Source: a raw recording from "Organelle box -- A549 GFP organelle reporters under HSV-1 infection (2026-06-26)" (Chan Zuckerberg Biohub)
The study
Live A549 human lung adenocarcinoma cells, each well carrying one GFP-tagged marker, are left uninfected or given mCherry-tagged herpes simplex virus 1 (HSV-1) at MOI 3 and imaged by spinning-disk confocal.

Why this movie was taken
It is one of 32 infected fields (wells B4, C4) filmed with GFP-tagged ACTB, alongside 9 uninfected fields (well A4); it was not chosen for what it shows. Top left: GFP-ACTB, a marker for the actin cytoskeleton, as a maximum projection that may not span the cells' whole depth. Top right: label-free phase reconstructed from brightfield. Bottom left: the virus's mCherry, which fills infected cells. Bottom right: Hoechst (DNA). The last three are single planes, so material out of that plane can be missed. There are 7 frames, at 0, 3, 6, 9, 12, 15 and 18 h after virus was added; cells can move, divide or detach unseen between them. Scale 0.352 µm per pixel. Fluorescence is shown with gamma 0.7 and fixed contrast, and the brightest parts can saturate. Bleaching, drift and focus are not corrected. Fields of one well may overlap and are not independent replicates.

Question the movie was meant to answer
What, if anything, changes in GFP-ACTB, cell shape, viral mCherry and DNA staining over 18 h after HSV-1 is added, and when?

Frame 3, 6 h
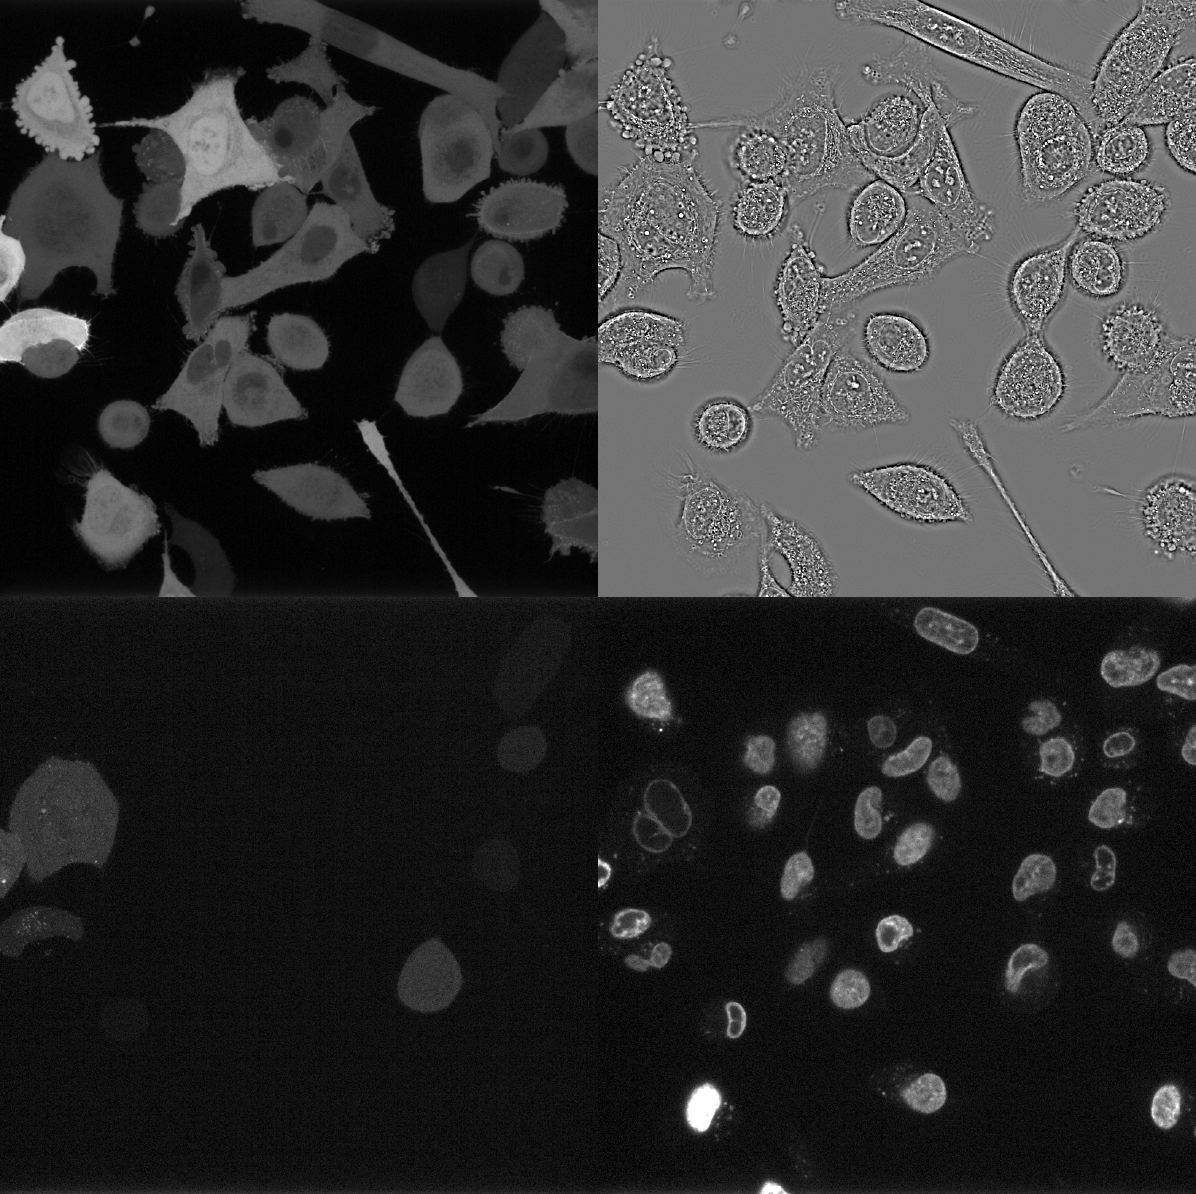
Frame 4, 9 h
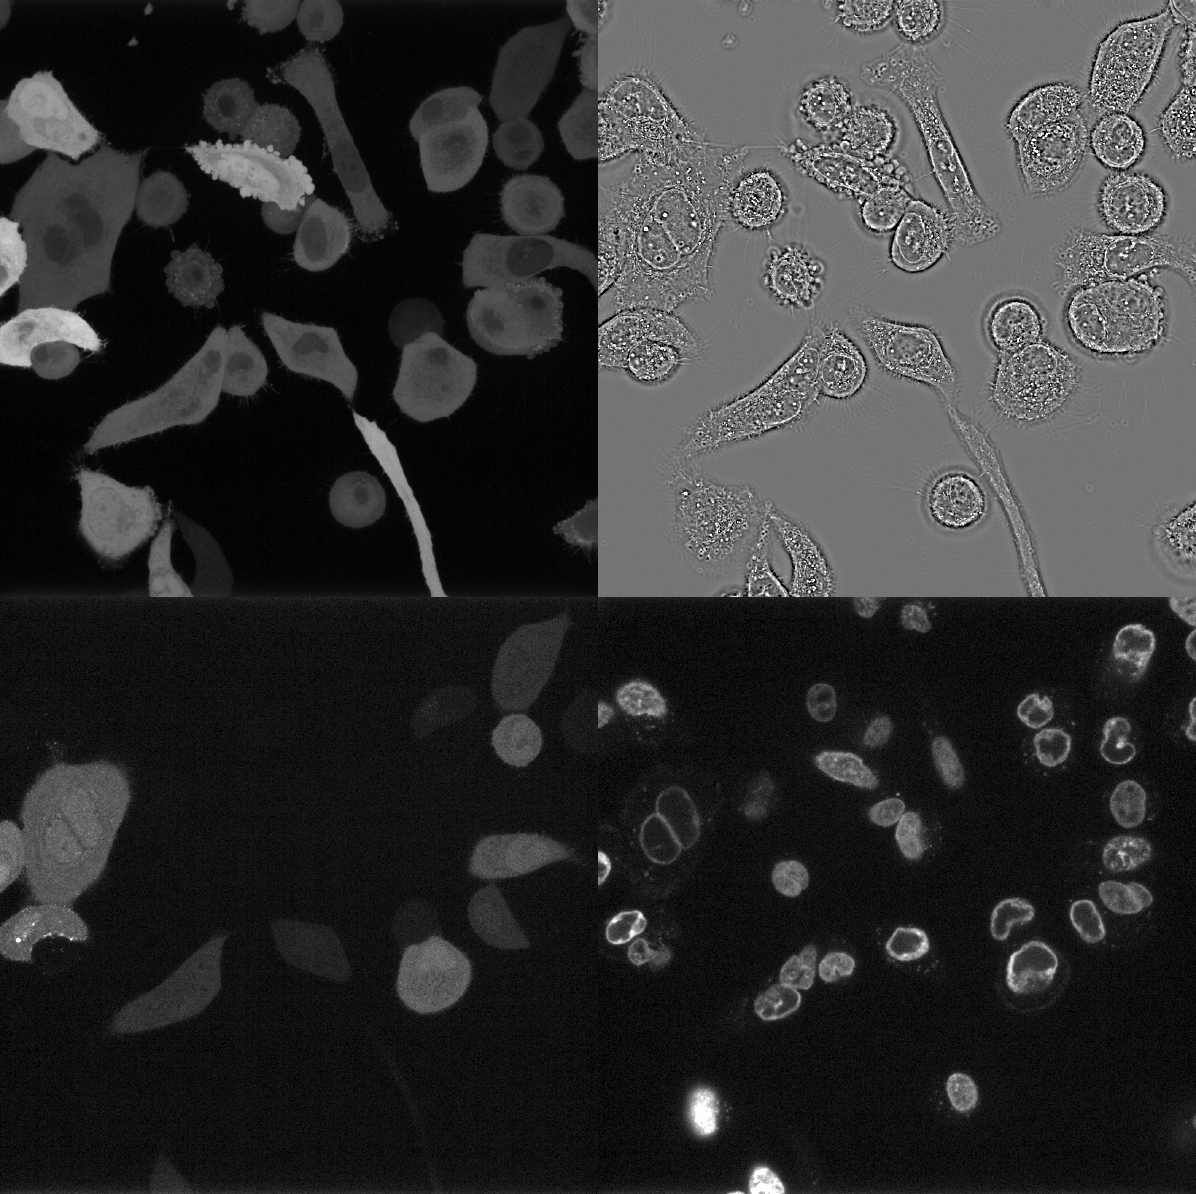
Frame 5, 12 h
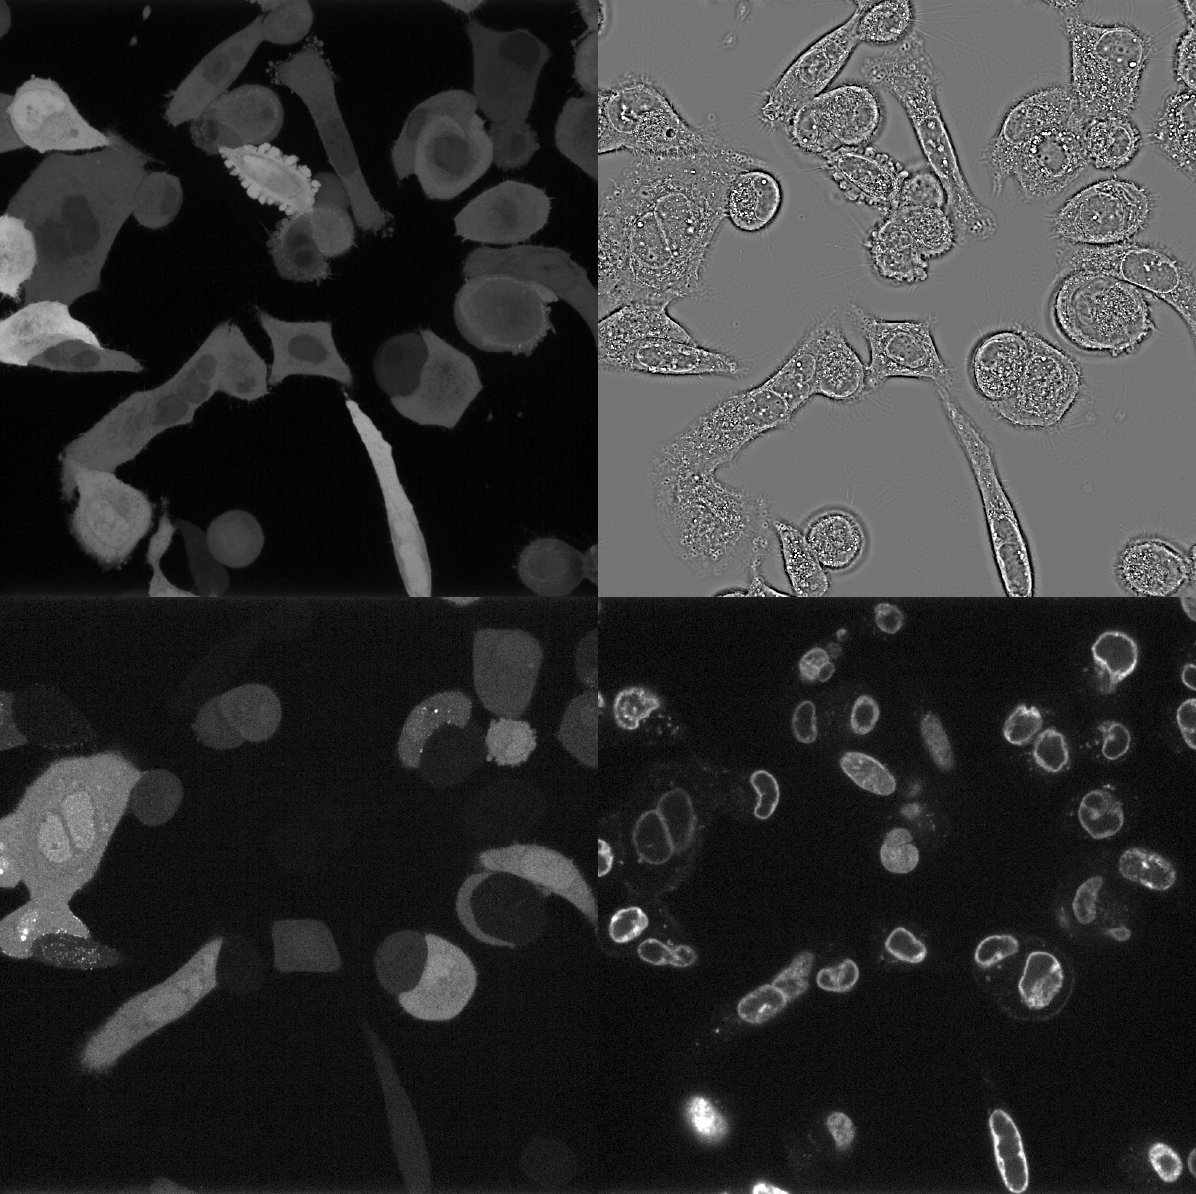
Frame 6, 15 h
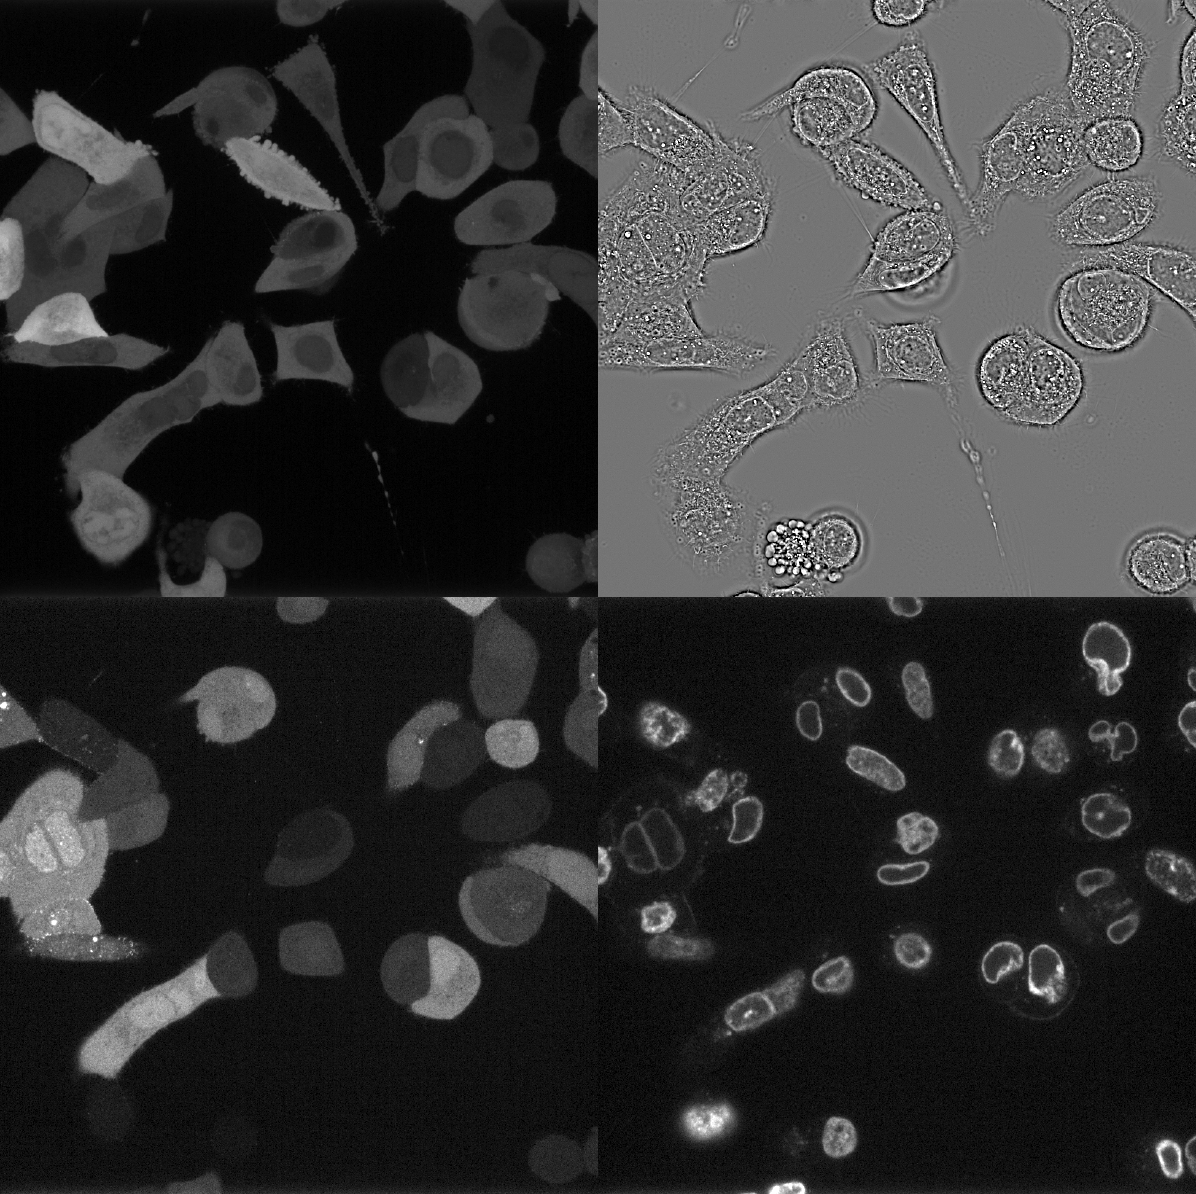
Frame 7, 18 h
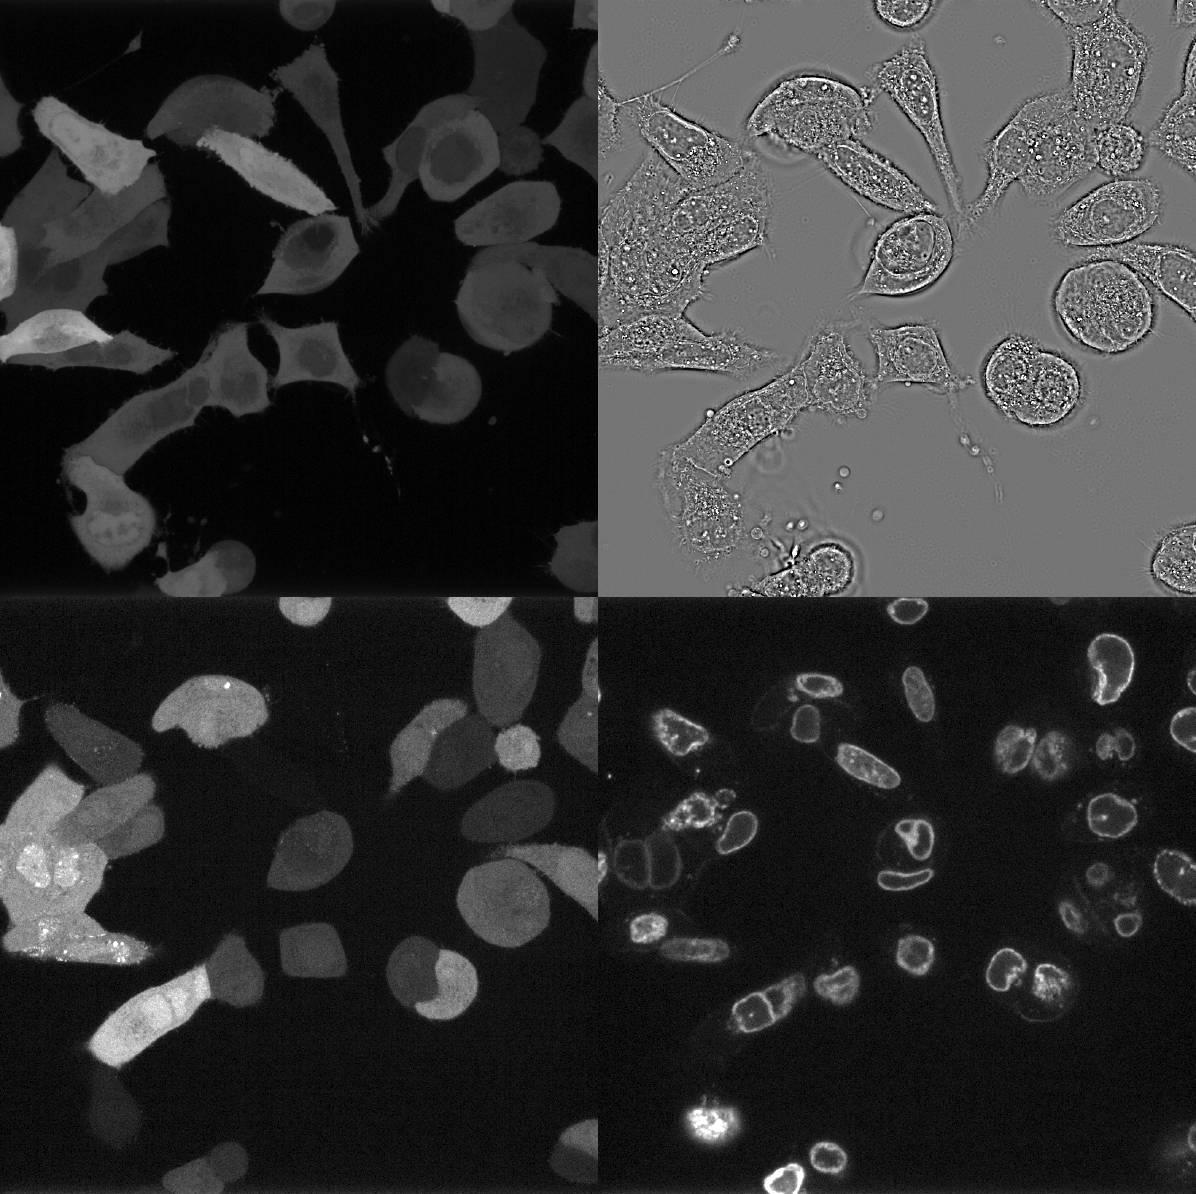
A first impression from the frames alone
Viral mCherry builds up in both nuclei, then becomes patchy inside the DNA shells in both together. Seen: mCherry is even at 6 h, then exceeds the cytoplasm in both nuclei at 9-15 h (about 1.2 to 1.3-1.4 times in the notes). At 18 h it forms bright patches that look smaller and more separated than the full ovals at 15 h, while GFP-ACTB stays low in the nuclei. Known: replication compartments enlarge, merge and push host chromatin to the rim, and free mCherry can normally enter nuclei. Inference: the reporter may be retained in, or excluded from, viral compartments that reorganise late. The two nuclei change in step, which suggests a signal shared through the cytoplasm. Nuclear thickness in a flat cell could account for part of the enrichment, but less readily for the patches.

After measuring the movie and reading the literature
Viral red marker gathers in both nuclei
In one cell that already had two nuclei, red-labelled herpes virus protein rose inside both nuclei to about 1.4 times the surrounding level and then showed a few small bright specks; milder nuclear build-up occurs in about half to 60% of the other infected nuclei measured, so this looks like ordinary handling of a viral protein, of a cause not tested here.

What could not be tested comes first: without the construct, z-stacks, capsid or ICP8 staining, or a free-mCherry control, the cause remains inferred. A population test of whether late foci are specifically nuclear came out weak.

In the broad binucleate cell, which already had two nuclei at 0 h, red signal is even at 6 h (nucleus/cytoplasm 1.03/1.05) and reaches 1.43/1.39 at 15 h and 1.46/1.40 at 18 h; three choices of cytoplasmic ring agree. This rise, in 2 of 2 nuclei, is secure. At 18 h both nuclei are grainier, with three foci each by one threshold and 0/1 at 15 h. By each nucleus's own noise, nucleus 1 has three foci at 4 SD and none at 5 SD, so its foci are marginal.

The nuclei do not break into separate patches: 97% and 89% of their interior stays at least 15% above cytoplasm, with foci on about 3%. Focus formation is not strictly in step, since only one nucleus has a clear focus at 15 h.

Nuclear enrichment recurs in 3 of 3 other infected fields, and the one uninfected field has no red signal. At 18 h, 57 of 94 infected nuclei exceed 1.15, or 41 of 89 with a stricter ring. But the population median is flat from 9 h, and of 16 nuclei linked from 9 to 18 h, 9 rose, 3 were flat and 4 fell. Foci occur in 31 of 89 nuclei but also 27 of 89 cytoplasmic rings at 18 h; their density favours nuclei clearly at 9 h (1.06 v 0.23 per 1,000 px) and hardly at 18 h (0.69 v 0.56).

A shared cytoplasmic signal is neither supported nor refuted. Proxy pairs give p = 0.057 without independence. Cells with unlike nuclei appear to be fusions, so they are not clean counter-cases. Common infection age and protein supply suffice.

The leading explanation is retention of a tagged viral protein, perhaps VP26, in the chromatin-poor interior, with assembly or aggregation foci in some cells. VP26-mCherry in chromatin-empty regions (PMC8673650) and nuclear aggregates of tagged VP26 (PMC3432071) are published. Free mCherry with a geometric contribution explains the mild diffuse enrichment about as well, but not the foci. mCherry is a single plane, so projection did not create the pattern, but material above or below could contribute. What is left as new is one cell's parallel rise; interest is low.

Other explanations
1. Free mCherry, nucleus favoured by accessible volume and by swelling or cell flattening (about 28%). For: enrichment is usually mild and its population median flat. Against: same flat cell was 1.03-1.05 at 6 h; foci reach 3.7 times nuclear median in one other nucleus. It needs a separate cause for foci.
2. Focal-cell specks are overlying vesicles or cytoplasm, or noise (about 10%). For: single plane; nucleus 1 has none at 5 SD; cytoplasmic foci are nearly as dense as nuclear ones across fields at 18 h. Against: specks lie inside the Hoechst outlines and adjacent cytoplasm of this cell is poorer in them.
3. Specks are the replication compartments (about 2%). Against: DNA is at the rim by 6 h, yet foci cover about 3% at 18 h.
Separate question, a shared cytoplasmic signal: not supported, not refuted (about 4%). Proxy pairs (close nuclei, matched cytoplasm, pooled times): 8 both spotted, 8 one, 11 neither; p = 0.057, pairs non-independent and unverified. Cells with differing nuclei exist, but the other2 cell had one nucleus in view until 6 h and two at 9 h, and the other3 pair looks like separate cells early on; these are probably fusions with different nuclear histories and are not clean counter-cases. Shared infection age and protein supply suffice for the parallel rise.

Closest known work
Nearest, PMC8673650 (opened, passages). Same: live spinning disk, single plane, Hoechst plus VP26-mCherry HSV-1; signal concentrated in growing chromatin-empty regions at 4, 8, 12 h, which ICP8-stained compartments fill. Fig 1A by its caption shows this kind of image. Differs: Vero cells, known construct, separate time points, capsid tracking, no two-nucleus comparison.
PMC3432071 (opened, passages). Same: tagged VP26 forms nuclear aggregates depending on tag, cell type and progression; tested aggregates were not replication compartments. Differs: fixed, mainly 9 h, Vero mostly, GFP/mRFP tags.
PMC4482649 (opened, passages): mCherry expressed from a CMV cassette in HSV-1, so free-reporter viruses exist; no localisation in passages read.
Abstract or opening only: PMC6832731, PMC5378911, PMC5473834, PMC8123221. One search on coordination between nuclei found nothing relevant.
Left as new: only that the diffuse rise ran in parallel in two nuclei of one cell.

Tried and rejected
Saturation: too few pixels. Gamma: linearised first. Ring-distance choice: ratios hold. Static thickness: ratio near 1 at 6 h; later flattening, swelling or focus change not excluded. First 18 h outline of nucleus 2 overlapped a neighbour and inflated variation to 0.212; redone. Match of foci with large phase-bright bodies: none consistent by eye. Late switch across the population: nuclei with bright p99 12/49, 19/66, 20/89, 28/94 at 9-18 h; with foci 15/46, 21/65, 27/86, 31/89; no strong trend. General rise: 12 to 18 h, 16 rise, 14 flat, 7 fall of 37, median +0.04, p = 0.04; 9 to 18 h, 9, 3, 4 of 16, p = 0.10 (linked by position, not verified by eye). My earlier use of fused cells against synchrony was withdrawn. Projection: mCherry is a single plane, so projection cannot create its pattern; GFP is projected and not used. Downsizing could merge neighbouring specks; 3 h spacing hides order.

